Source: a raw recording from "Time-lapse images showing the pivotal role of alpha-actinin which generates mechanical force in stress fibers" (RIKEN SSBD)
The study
The authors compare mouse C2C12 myoblasts expressing an shRNA against all four isoforms of the actin crosslinker alpha-actinin (a knockdown, not a knockout) with cells expressing a non-targeting shRNA. The dataset holds confocal time-lapse of stress fibers, FRAP of GFP-actin and phase-contrast migration movies on glass or 2.3 kPa polyacrylamide gel.

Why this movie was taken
It is one of several control recordings in a single-cell migration assay, collected for comparison with knockdown cells. Live cells with non-targeting shRNA were seeded sparsely on fibronectin-coated glass and grown overnight. Grey is phase contrast (Nikon BioStation IM, 37 C, 5% CO2); there is no fluorescence. Single panel, 25 frames, 10 min apart, 0 to 240 min; 0.441 µm per pixel, field 353 x 265 µm. No stimulus or drug is recorded. Seven focal planes 2 µm apart were recorded; one plane, the sharpest overall, is shown throughout, so material at other heights may be blurred. Contrast is fixed and bright halos can clip; there is no drift or background correction. Whole-field brightness changes are probably instrumental, and stationary blurred rings or shading probably out-of-focus material or optics (both inferred). This movie was not selected for its content and may be uneventful.

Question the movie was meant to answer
How do control cells on glass behave over 4 hours, in position and in shape?

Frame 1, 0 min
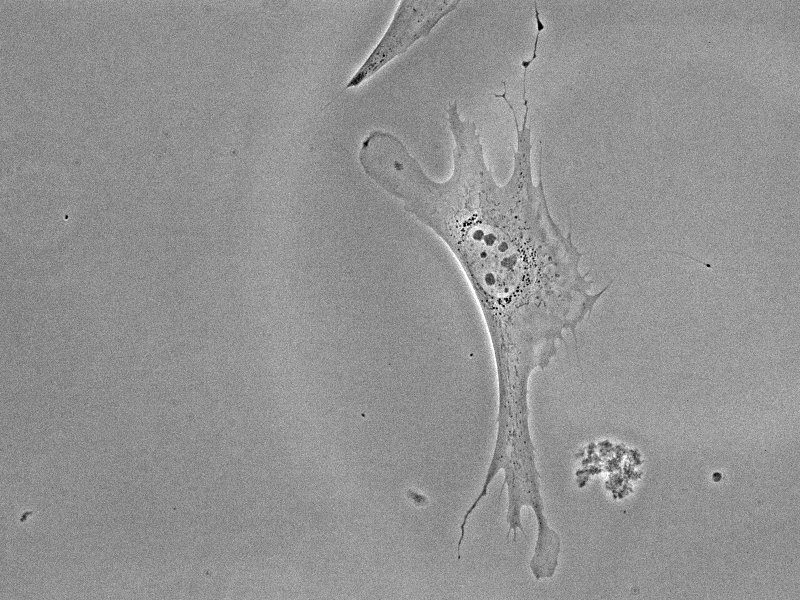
A C2C12 myoblast migrates by coupling actin polymerisation at its edge to integrin adhesions on fibronectin, while myosin II pulls on actin bundles to move the body and detach the rear. Alpha-actinin crosslinks those bundles and links actin to adhesions. This control cell should retain it, so the recording asks how far such a cell travels and reshapes over four hours on stiff glass, as the baseline for the knockdown.

The cell is alive, in interphase and well spread, roughly 200 µm long, with an intact oval nucleus holding several dark nucleoli. Dark granules, probably lysosomes or lipid droplets, cluster around the nucleus, and fine threads nearby may be mitochondria. Its outline suggests adhesion under tension: a long, smooth concave side is probably held by contractile actin cables between anchored ends, though phase contrast shows neither fibers nor adhesions directly. The cell is multipolar, with a broad rounded lobe and pointed arms at one end, a ragged, spiky flank, and a narrow tail ending in a small paddle. Thin, beaded, branched strands look like retraction fibers, hinting that the edge has recently withdrawn there. The rounded lobe could be a leading lamella, but one frame cannot establish direction. A second cell tapers into the field, and a fine straight thread about 15 µm long runs ahead of its tip, probably its own retraction fiber or filopodium, across the space the lobe faces.

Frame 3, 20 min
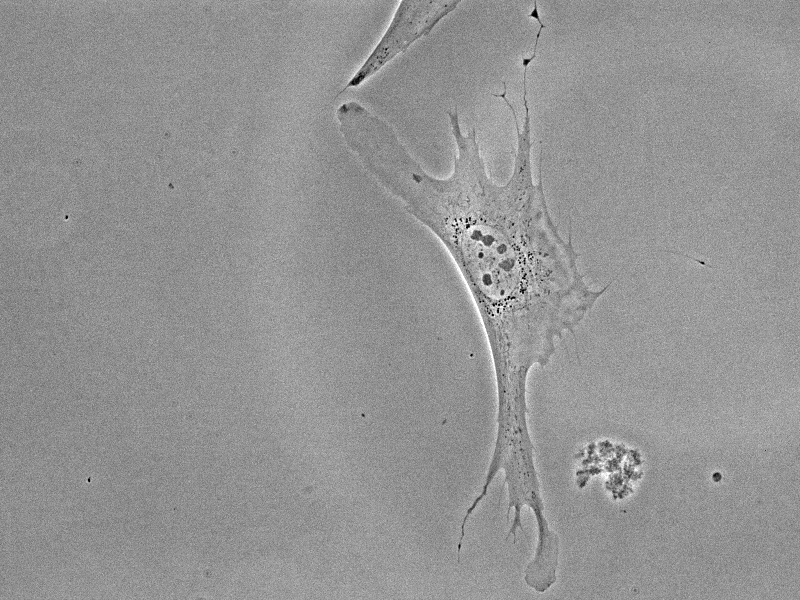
The cell is protruding at opposite ends without yet moving its body. The rounded lobe lengthens steadily, its tip advancing about 17 µm in 20 min, while the nucleus shifts only about 1 µm. This supports the lobe as an active lamella, probably driven by Arp2/3-dependent actin assembly and held by new adhesions. Its dark tip patch reforms as the edge advances, consistent with ruffling.

A dark particle in the lobe moves about 10 µm toward the nucleus while the tip goes outward. Actin retrograde flow could carry it if it sits on the cell surface; an internal vesicle moved by motors is the alternative.

The paddle also advances, by roughly 5 µm, so the "tail" is not simply a retracting rear. Not every edge is gaining ground: the broad side arm next to the lobe notches in by about 7 µm and begins to split into two prongs, probably as membrane under tension pulls back between anchored points. The other arms and the concave edge largely hold, suggesting that anchorage and competing protrusions restrain the body. The lobe now lies within a few micrometres of the fine thread on the neighbour's tip, but contact is not clear.

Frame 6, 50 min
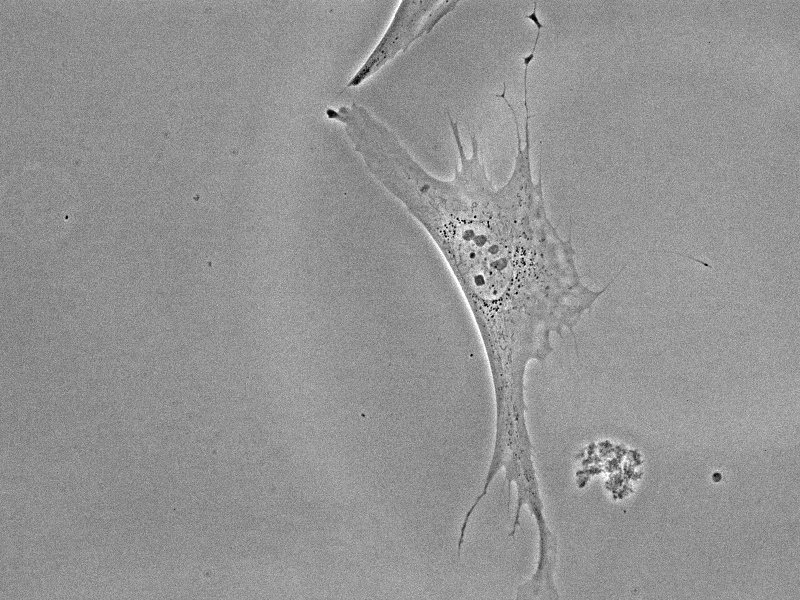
The cell's leading lobe stalls and reorganises, while the body is shifted sideways rather than drawn after it. By 30 min the lobe has broadened and its front lies along the neighbour's fine thread, right up to the neighbour's tip. It then pushes a narrow side process past the neighbour, about 12 µm beyond its 20 min position by 40 min. By 50 min that process has pulled back most of the way into a dense, dark knob and the rest of the front has withdrawn about 6 µm from the neighbour's tip, leaving the thread bare again. New actin-based protrusion probably failed to anchor, and contraction thickened it. Meeting the neighbour and then pulling back would fit contact inhibition of locomotion, but the neighbour barely moves, so an ordinary protrusion-retraction cycle fits too.

The nucleus shifts about 3.5 µm toward the concave side, and that edge bows outward with it by a similar amount, suggesting that myosin-driven tension is repositioning the body. In the side arm next to the lobe, the notch deepens by about 10 µm, leaving two narrow prongs.

The particle still moves nucleus-ward but slows near the lobe's base, consistent with retrograde flow weakening away from the front, without excluding vesicle transport. The opposite paddle keeps extending until it leaves the field, so the cell remains stretched between competing ends.

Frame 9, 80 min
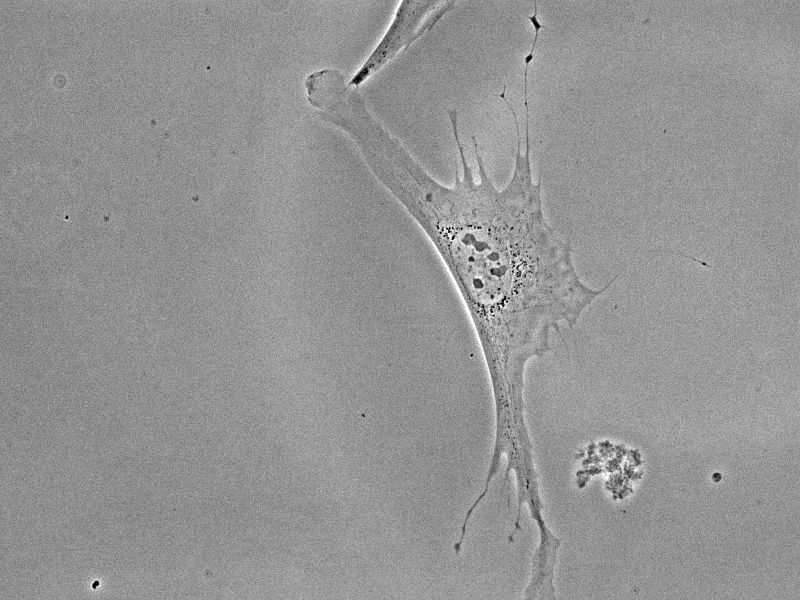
The cell restarts protrusion at its leading lobe, so the collapse at 50 min was temporary. By 60 min the dense knob has flattened into a broad front, and over the next 20 min that front pushes about 15 µm past the neighbour's tip, ending as a thin, rounded head with dark, probably ruffling margins. Renewed branched-actin assembly, with new adhesions holding it, would explain this. The lobe now directly abuts the neighbour, crossing its fine thread, without pulling back. This weakens contact inhibition as the cause of the earlier collapse, though phase contrast cannot show whether the membranes adhere.

The body is not following: the nucleus drifts about 2 µm away from the lobe. Beside the lobe, the membrane between the two prongs of the side arm draws back a further 11 µm or so, reducing a once broad arm to two thin strands like retraction fibers. Cortical tension pulling between points that stay attached would do this. The particle creeps about 4 µm in roughly the same direction as the nucleus, so part of its motion may now be shared with the body. The cell is elongating at one point while withdrawing at another rather than translocating, with its opposite end still extended.

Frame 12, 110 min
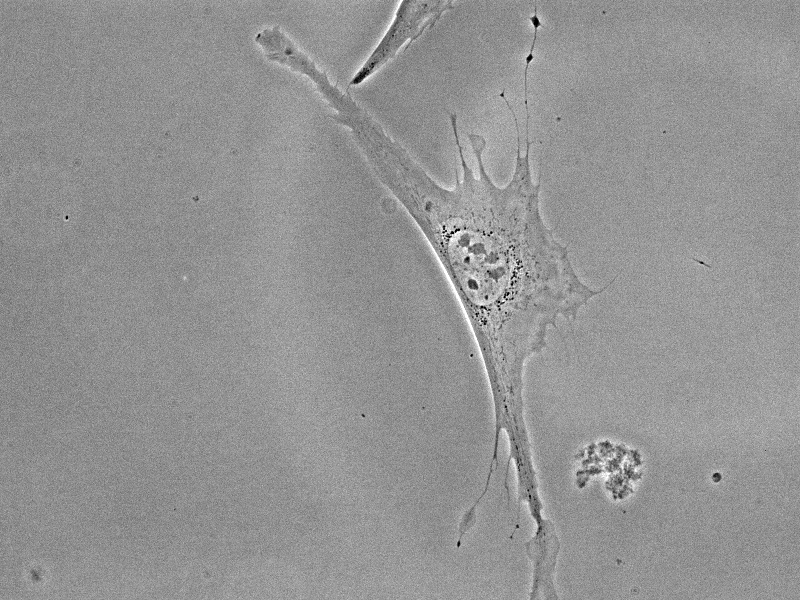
The cell extends its leading lobe without shifting its body along the same axis. The tip advances about 30 µm well beyond the neighbour, about half of it in the first 10 min and then only 7–8 µm per 10 min, probably because actin assembly continues but membrane tension or weaker anchorage increasingly resists it. The advancing part narrows to a neck with spurs at its old shoulder, suggesting contraction between adhesions that persist. A fine thread still joins the neighbour's tip to the lobe. The neighbour carried such a thread before the lobe arrived, so this is probably its own retraction fiber or filopodium, now touched by the lobe, although a new attachment may have formed along it.

Remodelling also occurs elsewhere: one of the thin side strands swells into a small fan, suggesting that a tether can resume lamellar protrusion. Near the opposite end, the web between two branches withdraws about 10 µm while the branch persists with a swelling, probably cortical tension pulling against anchored tips.

The nucleus drifts only about 2 µm, toward the concave edge, while the particle moves about 4 µm toward the nucleus. Their differing directions weaken my suggestion of shared motion.

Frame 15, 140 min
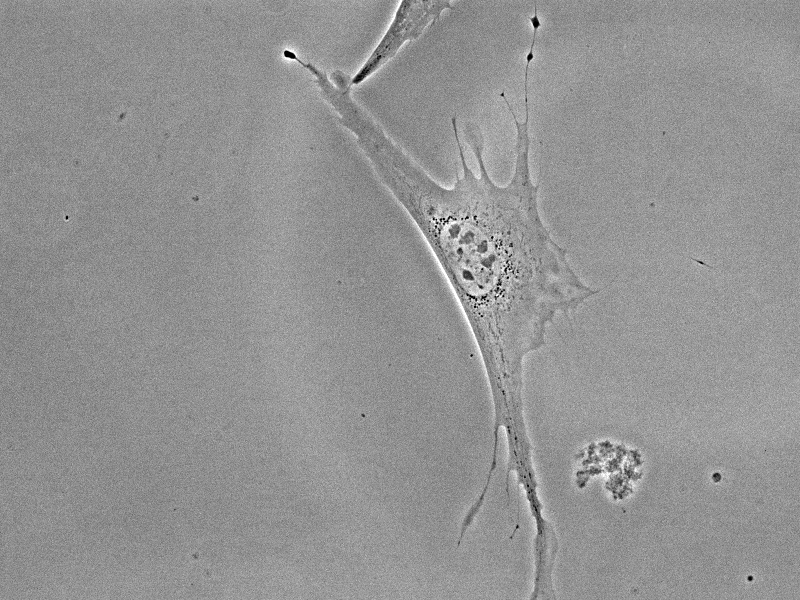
The cell is now withdrawing the lobe it extended until 110 min, so the earlier slowing probably led into failure of the protrusion. The tip retreats steadily, about 5 µm per 10 min and 15 µm in all, as its flat head condenses into a dark knob on a thin stalk. Loss of front adhesions and actomyosin contraction would explain this. The tip lies well beyond the neighbour, so direct contact there is an unlikely trigger. At 140 min a small rounded protrusion appears beside the neighbour's tip; it could be a new lamella or a bleb.

The nucleus moves about 5 µm toward the lobe's base, its clearest shift along this axis, while the particle moves only about 2 µm toward it. With the side arms and opposite end still extended, this looks like internal repositioning rather than whole-cell migration.

The little fan enlarges, then turns paler. Between 130 and 140 min, cytoplasm fills about 15 µm of the gap between two neighbouring retraction-fiber-like strands, suggesting that old tethers can guide renewed spreading, although the strands may instead have zipped together.

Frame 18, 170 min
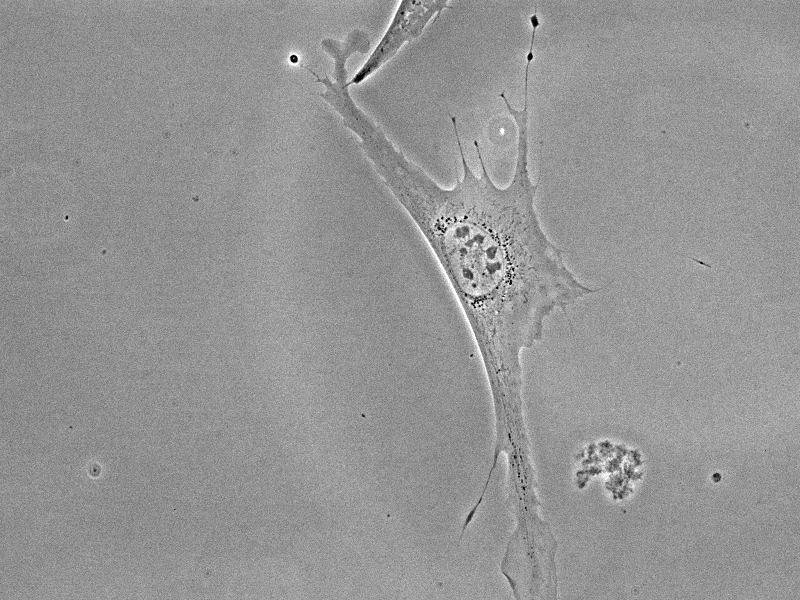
The cell now shifts protrusion from its failing lobe tip to two other sites. Beside the neighbour's tip, the small bump grows about 10 µm in the first 10 min and more slowly after that, fanning into a thin, two-lobed sheet. This sustained flat growth favours a lamella built by Arp2/3-driven actin over the bleb I had considered. The old tip knob rounds up on a beaded thread and moves only about 2–3 µm, as if drained of cytoplasm but still tethered. A short dark strand still joins the neighbour's tip to the lobe.

At the opposite end, the crotch between branches advances about 14 µm by 150 min, then holds. A veil with a dark, probably ruffling margin fills in along a strand, and from there a lamella sweeps down the side of the tail: its broadest point travels about 20 µm by 160 min and another 12 µm by 170 min, and the dense tail flattens to more than twice its width as it passes. A front travelling along an already attached tail supports tether-guided spreading over zipping of strands. Granules lie in rows there, probably along microtubules.

The side fan collapses to a thread by 160 min. The nucleus shifts about 2 µm away from the concave edge and turns slightly, by roughly 10°, so the cell remains stretched, without net migration.

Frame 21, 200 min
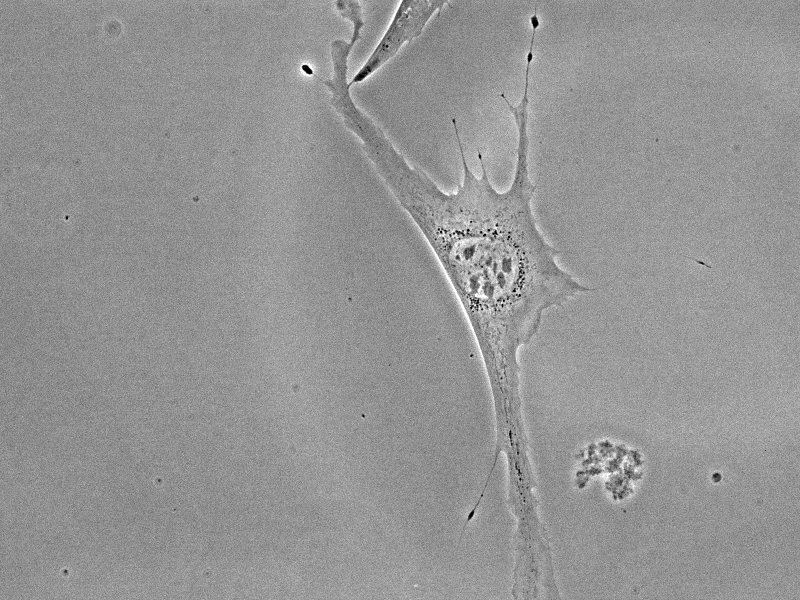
The nucleus is now turning within an anchored cell, which bears out the slight turn at 170 min. Its nucleolar pattern rotates by very roughly 100° in 30 min, slowly at first and fastest in the last 10 min, though matching nucleoli across that last step is less certain. Its centre moves about 6 µm away from the lobe and concave edge, and its outline becomes rounder. Which motor turns it cannot be told here: in glioma lines, nuclear movement depends on dynein or on actomyosin according to the line (PMC3972233). Turning is not special to this cell, since the nucleus of another control myoblast rotated by a similar amount with its nucleoli intact throughout. The sharp border and clear nucleoli show that the envelope has not broken down, but do not exclude G2 or early prophase, because nucleoli lose their visible structure only late in prophase (PMC8823707).

The new lamella extends alongside the neighbour until it leaves the field, at least 12 µm farther, narrowing into a neck behind its head. The old knob is reeled in about 7 µm, supporting contraction of its tether. Near the opposite end, one flank of the flattened tail withdraws about 5 µm, so the tether-guided spreading was partly transient. Protrusion and retraction again reshape the cell with little net travel.

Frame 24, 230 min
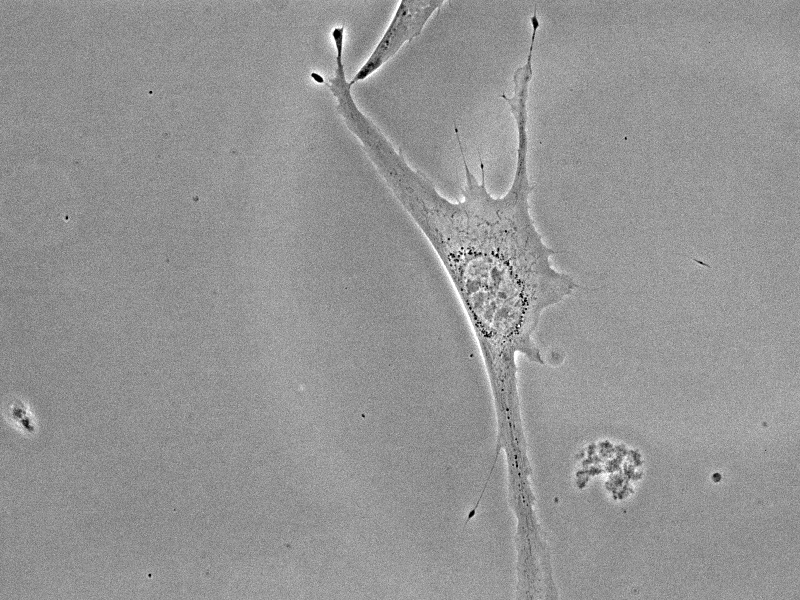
The cell is now moving its nucleus away from the failing lobe and toward the opposite end, its largest internal displacement so far. The nuclear centre travels about 13 µm, fastest in the last 10 min at roughly 7–8 µm, and the granules move with it. The nucleus keeps turning, at least until 220 min, and lengthens along the cell. Nuclear pulling by actomyosin or by microtubule motors could explain this. Its nucleoli lose contrast and look fragmented at 230 min, although specks on the glass and the granules hugging the nucleus stay equally sharp, so a change of focus does not explain it. Nucleoli coming apart in late prophase would fit. A change in nuclear height remains possible, because nucleoli in another control cell faded and partly sharpened again long before it divided, and this cell remains spread, so mitotic entry is unproven.

The new lamella retreats into view by 210 min, stays spread until 220 min, then collapses into a dark knob on a thin stalk. The older knob is reeled in about 6 µm. Meanwhile, cytoplasm advances about 14 µm along the long side arm, widening it and bulging into a small lobe by 230 min, and a spike emerges near the tail's base. The anchored outer ends suggest internal redistribution, not yet whole-cell migration.

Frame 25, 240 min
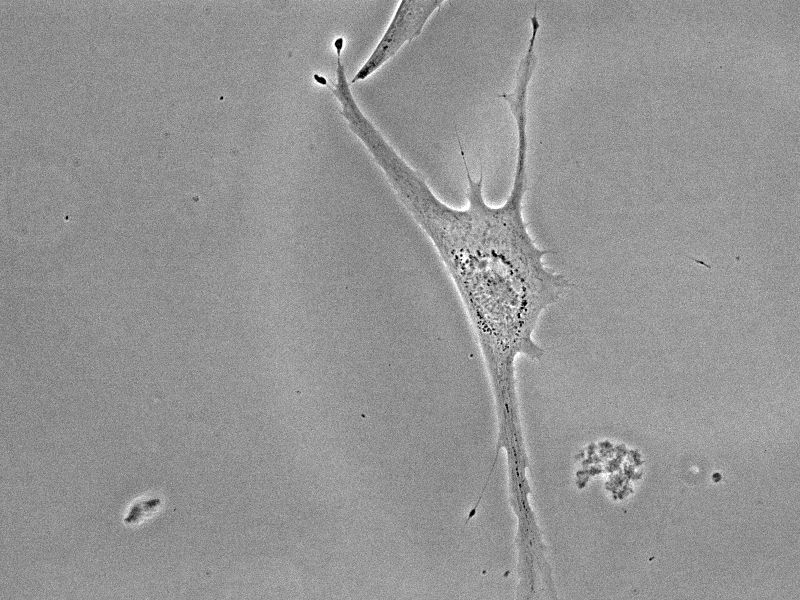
The cell is probably entering mitosis, with its nuclear envelope breaking down as recording ends. The smooth nuclear border and nucleolar patches are replaced by a finely mottled region, while dark granules still outline the former nucleus. Stepwise nucleolar loss from 230 min fits late prophase leading into prometaphase, when nucleoli visibly come apart (PMC8823707). Refocusing is unlikely, since the granules around this region and specks on the glass remain sharp, but no separate chromosomes or spindle are clear. In another control recording, a myoblast passed through a similar mottled, granule-ringed stage 10–30 min before its chromosomes lined up, also while still spread, which strengthens the reading. The earlier nuclear turning is weaker evidence, because a non-dividing control nucleus turned too.

The cell body draws in while its longer arms stay tethered: the webs between arms retreat about 3–5 µm, one thin side strand loses its end bead inward by about 10 µm and its partner is almost taken up, the flank becomes scalloped with fine spikes, and the lobe's newer knob is reeled in about 4 µm. Adhesion loss and cortical contraction preceding rounding could explain this; in other cells adhesions shrink in G2, hours before mitosis (PMC6122981). Cytoplasm still advances toward the long arm's tip. The nucleus has nearly stopped moving. Over four hours, this control cell reshaped repeatedly with little net travel, possibly influenced late by approaching division.

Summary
A migrating myoblast pushes its edge out by actin polymerisation, anchors it through integrin adhesions on fibronectin, and uses myosin II to pull on the body and rear. This cell protruded strongly, but its competing anchored ends kept the body in place. One lobe advanced from 0 min, met the neighbour's fine thread and tip at 30 min, drew its leading process back into a dense knob by 50 min, regrew past the neighbour's tip until 110 min, then withdrew by 140 min. From 140 min a new lamella arose beside the neighbour, extended until about 200 min and had collapsed by 230 min. At the opposite end, another lamella swept along the tail from 150 to 170 min. These cycles probably reflect actin assembly outpacing adhesion, followed by contraction. One broad side arm was reduced to two thin strands by 80 min, and other tethers later refilled with cytoplasm. The nucleus drifted slowly, turned from about 170 min, then moved about 13 µm toward the opposite end between 200 and 230 min. By 240 min its border and nucleoli had largely disappeared, so the cell was probably entering mitosis while still spread.

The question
The movie answers partly. For shape, the evidence is clear: this control cell stayed elongated and multipolar throughout, while repeatedly extending, collapsing and replacing protrusions (0, 50, 110, 140, 200 and 240 min). For position, the nucleus ended only about 16 µm from its start, less than its own length, after drifting toward the concave edge (0–140 min) and then away from the lobe (200–240 min). Most of this was movement within an anchored outline, not whole-cell migration. One cell cannot represent the control population, the neighbour is mostly outside the field, and one end leaves it. Probable mitotic entry makes at least the last 10–20 min atypical, and a preceding G2, when adhesions shrink in other cells (PMC6122981), could colour more of the recording.

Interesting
1. The nucleus turned and moved before its border disappeared (170–240 min). Dynein or actomyosin may position the nucleus as division approaches, but another control nucleus turned by a similar amount without dividing, so this may be ordinary interphase behaviour. The movement is clear, the rotation fairly clear, and the link to mitosis weak. Imaging labelled chromatin and nuclear envelope past 240 min, in dividing and non-dividing cells and with dynein or myosin inhibited, would test it.

2. Cytoplasm refilled thin tethers beside the long side arm (130–140 min), along the tail at the opposite end (150–170 min) and along the long side arm itself (200–240 min). Retained adhesions may mark paths for renewed spreading. The refilling is fairly certain, the guidance less so, because strands can also zip together. Labelled paxillin and membrane would show whether old adhesions persist and seed new lamellae.

3. The lobe met the neighbour at about 30 min and withdrew, yet later grew past its tip and branched beside it, staying joined to it by a fine strand for much of the recording. Contact inhibition may be weak here, or contact may even support protrusion. The neighbour already carried such a thread before the lobe arrived, so the strand is probably not a new outgrowth. Confidence is low, because whether the membranes adhere is unproven. Membrane and cadherin labelling, with many paired and isolated cells compared, would test it.

